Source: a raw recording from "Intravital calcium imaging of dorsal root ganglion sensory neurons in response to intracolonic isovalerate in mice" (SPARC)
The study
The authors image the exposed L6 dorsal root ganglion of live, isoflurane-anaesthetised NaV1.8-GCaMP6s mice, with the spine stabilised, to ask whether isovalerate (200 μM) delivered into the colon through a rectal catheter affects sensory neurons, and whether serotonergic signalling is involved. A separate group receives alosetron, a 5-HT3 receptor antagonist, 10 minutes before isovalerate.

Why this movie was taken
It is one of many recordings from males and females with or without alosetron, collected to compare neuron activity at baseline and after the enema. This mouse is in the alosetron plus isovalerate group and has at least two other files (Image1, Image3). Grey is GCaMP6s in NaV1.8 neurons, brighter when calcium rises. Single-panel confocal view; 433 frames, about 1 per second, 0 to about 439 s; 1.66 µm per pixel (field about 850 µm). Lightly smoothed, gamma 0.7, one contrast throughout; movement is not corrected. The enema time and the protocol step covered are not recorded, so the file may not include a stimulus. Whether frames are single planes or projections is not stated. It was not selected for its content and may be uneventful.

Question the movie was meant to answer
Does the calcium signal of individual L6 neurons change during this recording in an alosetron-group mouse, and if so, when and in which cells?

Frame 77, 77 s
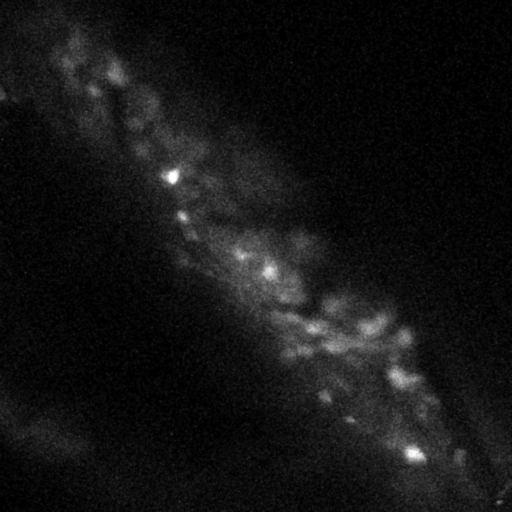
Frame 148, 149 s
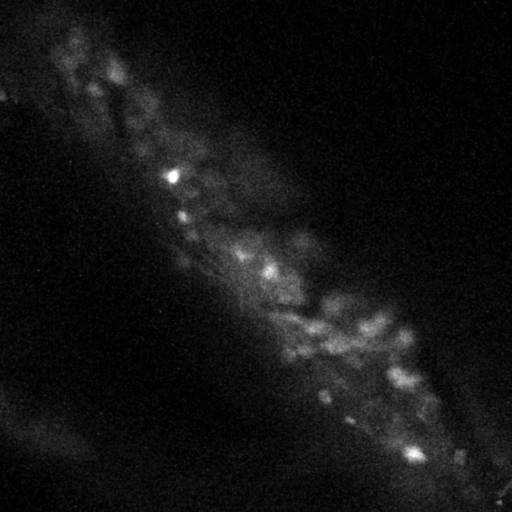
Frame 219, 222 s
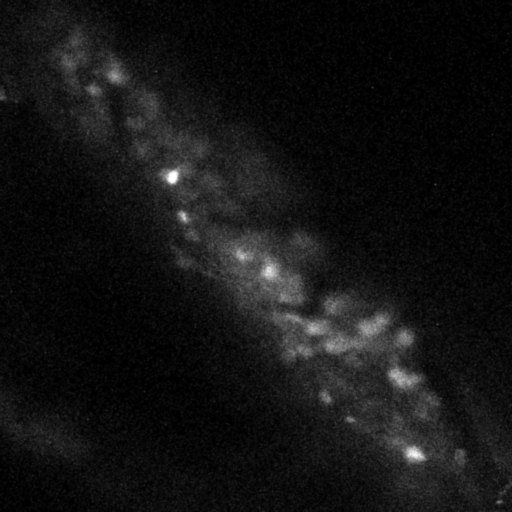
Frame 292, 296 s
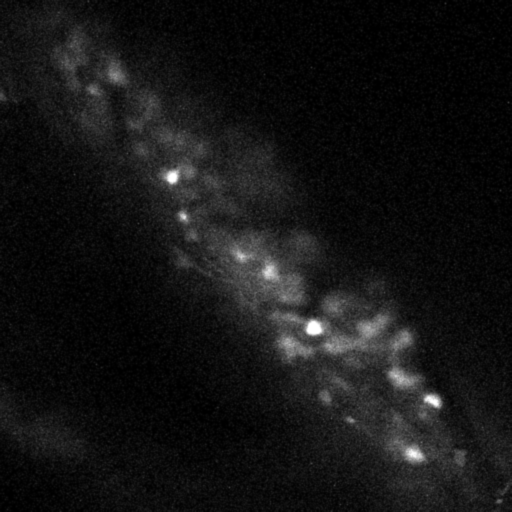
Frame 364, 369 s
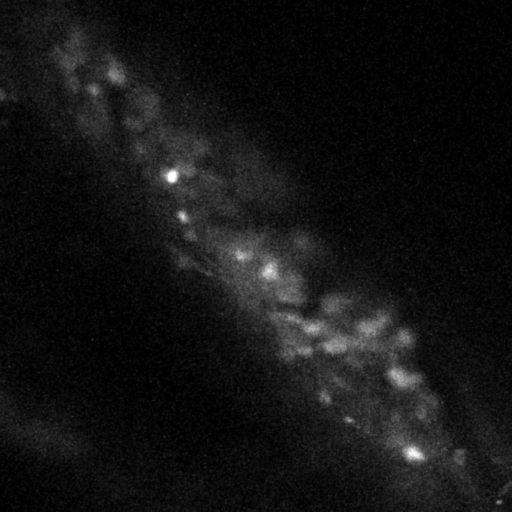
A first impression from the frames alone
The same small set of neurons joins both long bouts of one leader. Both long bouts (about 177-201 and 275-309 s) start in the burster alone. The outer-edge neuron joins about 8 s and then about 15 s later, and the soma below the burster brightens in both. That soma is visibly raised at 188, 296 and 301 s. Short bouts do not clearly engage the outer-edge cell. Two recurrences are few, but the repeated membership suggests a functional group, probably afferents of one receptive field or organ with different sensitivity (inference). The unequal lag argues against a fixed conduction or diffusion delay from leader to follower.

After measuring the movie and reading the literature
Late ganglion-wide burst, preceded by a smaller one
Two sensory neurons brighten during both long active spells of a third, but the second spell coincides with a burst of about two dozen neurons across the ganglion, so the pair look like early members of a large shared response rather than a private group following a leader.

Tests that failed or could not be run come first. The pairing should recur in other long bouts: it holds in 2 of 3, because a long burster bout in the same field (Image1) recruits neither follower. Membership should repeat in another animal: in 11-3c it is not above expectation among ever-active cells once motion is corrected (15 shared, 12.5 expected, p = 0.10). Image3 could not be aligned. Stimulus time, receptive field and organ are not in the data, so cause is untested.

Cell bodies in a dorsal root ganglion receive no synaptic input from one another to speak of, so joint activity usually means that their endings meet the same stimulus (established knowledge). The first reader saw one restless neuron with two long spells and two companions in both.

That core is real. The outer-edge cell, 234 µm away, is active only twice in the film, about 7 and 13-14 s after the burster's long spells begin; the neighbour joins about 7-8 s in. While the burster is bright alone, both stay within noise, so scattered light is not the cause.

The framing is wrong, though. At 288-308 s, 27 of 100 regions, 24 separate sites, are active, up to 451 µm from the burster; 18 are on together at 302 s where shuffling gives at most about 6, and the result survives four thresholds. Bout 1 has only three followers, one of them weak. So the two companions are early members of a large response. Of 26 non-burster responders they are first and second both to start and in strength, which suits a weak then a strong shared input. It is partly circular, since strong cells are easiest to detect in a weak episode. Their overlap with bout 1 is modest evidence (3 of 5 cells, p = 0.025, post hoc), and chance there remains a serious rival.

Population events exceed chance in 3 of 5 other movies, at different times; Image1 and 13-2f do not show one. Whether an enema, gut movement, bladder, anaesthesia or vessels cause them is unknown. Mild clumping of responders (41 vs 51 µm, p = 0.02) leaves a local vascular contribution possible.

The record reports none of this; its paper could not be opened. Graded distension recruiting scattered L6 afferents is known ex vivo (PMC6513768); synchronous clusters in vivo are known after nerve injury and not in sham mice (PMC12140901). What is left as new is small: one in vivo case where two cells active in a weak episode lead a large one. Enema timestamps, a colonic pressure trace and repeated events in the same field would settle it.

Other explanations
Genuine population event in bout 2, chance overlap in bout 1: about 25%; supported by only 2-3 cells, post hoc p = 0.025 and the Image1 bout; opposed by those cells being the first and strongest in bout 2.
Small private functional group (the first reader): about 8%; the recurrence is real but bout 2 involves 24 sites.
Burster drives the others by coupling or diffusion: about 4%; short bouts and the Image1 bout do not recruit, nearby control spots do not rise, distant cells do.
Within-ganglion vascular or clustered firing: about 6%; responders are mildly clumped (nearest neighbour 41 vs 51 µm, p = 0.02), which counts for it; against it, wide scatter, no unusual in-plane shift, and absence in uninjured mice in print. Vessels themselves were not measured.
Motion, focus or scattered light: about 2% for the main cells; sub-pixel focus change was not measured directly.
Lightened anaesthesia, limb or bladder input would count as shared peripheral input and cannot be separated.

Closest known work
PMC6513768 (opened), nearest: ex vivo GCaMP6f imaging of L6 DRG; graded colorectal distension or shear recruits scattered cells with low and high thresholds; 90.8% of recorded colorectal afferents in L6. Same: graded recruitment of dispersed L6 cells. Different: known stimulus, ex vivo, no burster. Left as new: an unlabelled in vivo event with two early, strong cells also active in a preceding weak episode, in one mouse.
PMC7991386 (opened): same group's optical recording method, same relation.
PMC12140901 (opened): clustered firing of neighbouring neurons after nerve injury, never in sham controls, triggered by vessel movement. Same: synchronous groups of about 10-20 cells in vivo. Different: injured, adjacent.
PMC8776619 (Zheng 2022; not available). PMC6824308, PMC9200837 (seen in searches, not opened).

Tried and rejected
Scattered light from the burster. In-plane motion. Stable leader-follower coupling: r 0.53 and 0.45 before 272 s come from one bout; 0.06 and 0.16 after 330 s; -0.06 and -0.25 in Image1. A wave spreading from the burster (onset-distance r 0.29). A small fixed set (24 sites). One fixed enema time: events in other files fall at different frames (about 70-105; 160-186 and 285-312; 260-277). Repeat membership in 11-3c (first p = 0.029 in a check, not sustained after motion correction). Population event in 13-2f (not above chance). Aligning Image3 with this field (failed).
Data preparation: the frames are lightly smoothed, gamma 0.7, one contrast; I undid the gamma, which cannot undo clipping. Smoothing of this kind cannot create events in cells hundreds of µm apart. Single plane or projection is unknown: overlap of cells at different depths could mislabel a soma, but would not produce synchronous rises at 24 sites. All 433 frames were used, so no excerpting within the file; how the file itself was cut relative to the enema is unknown.

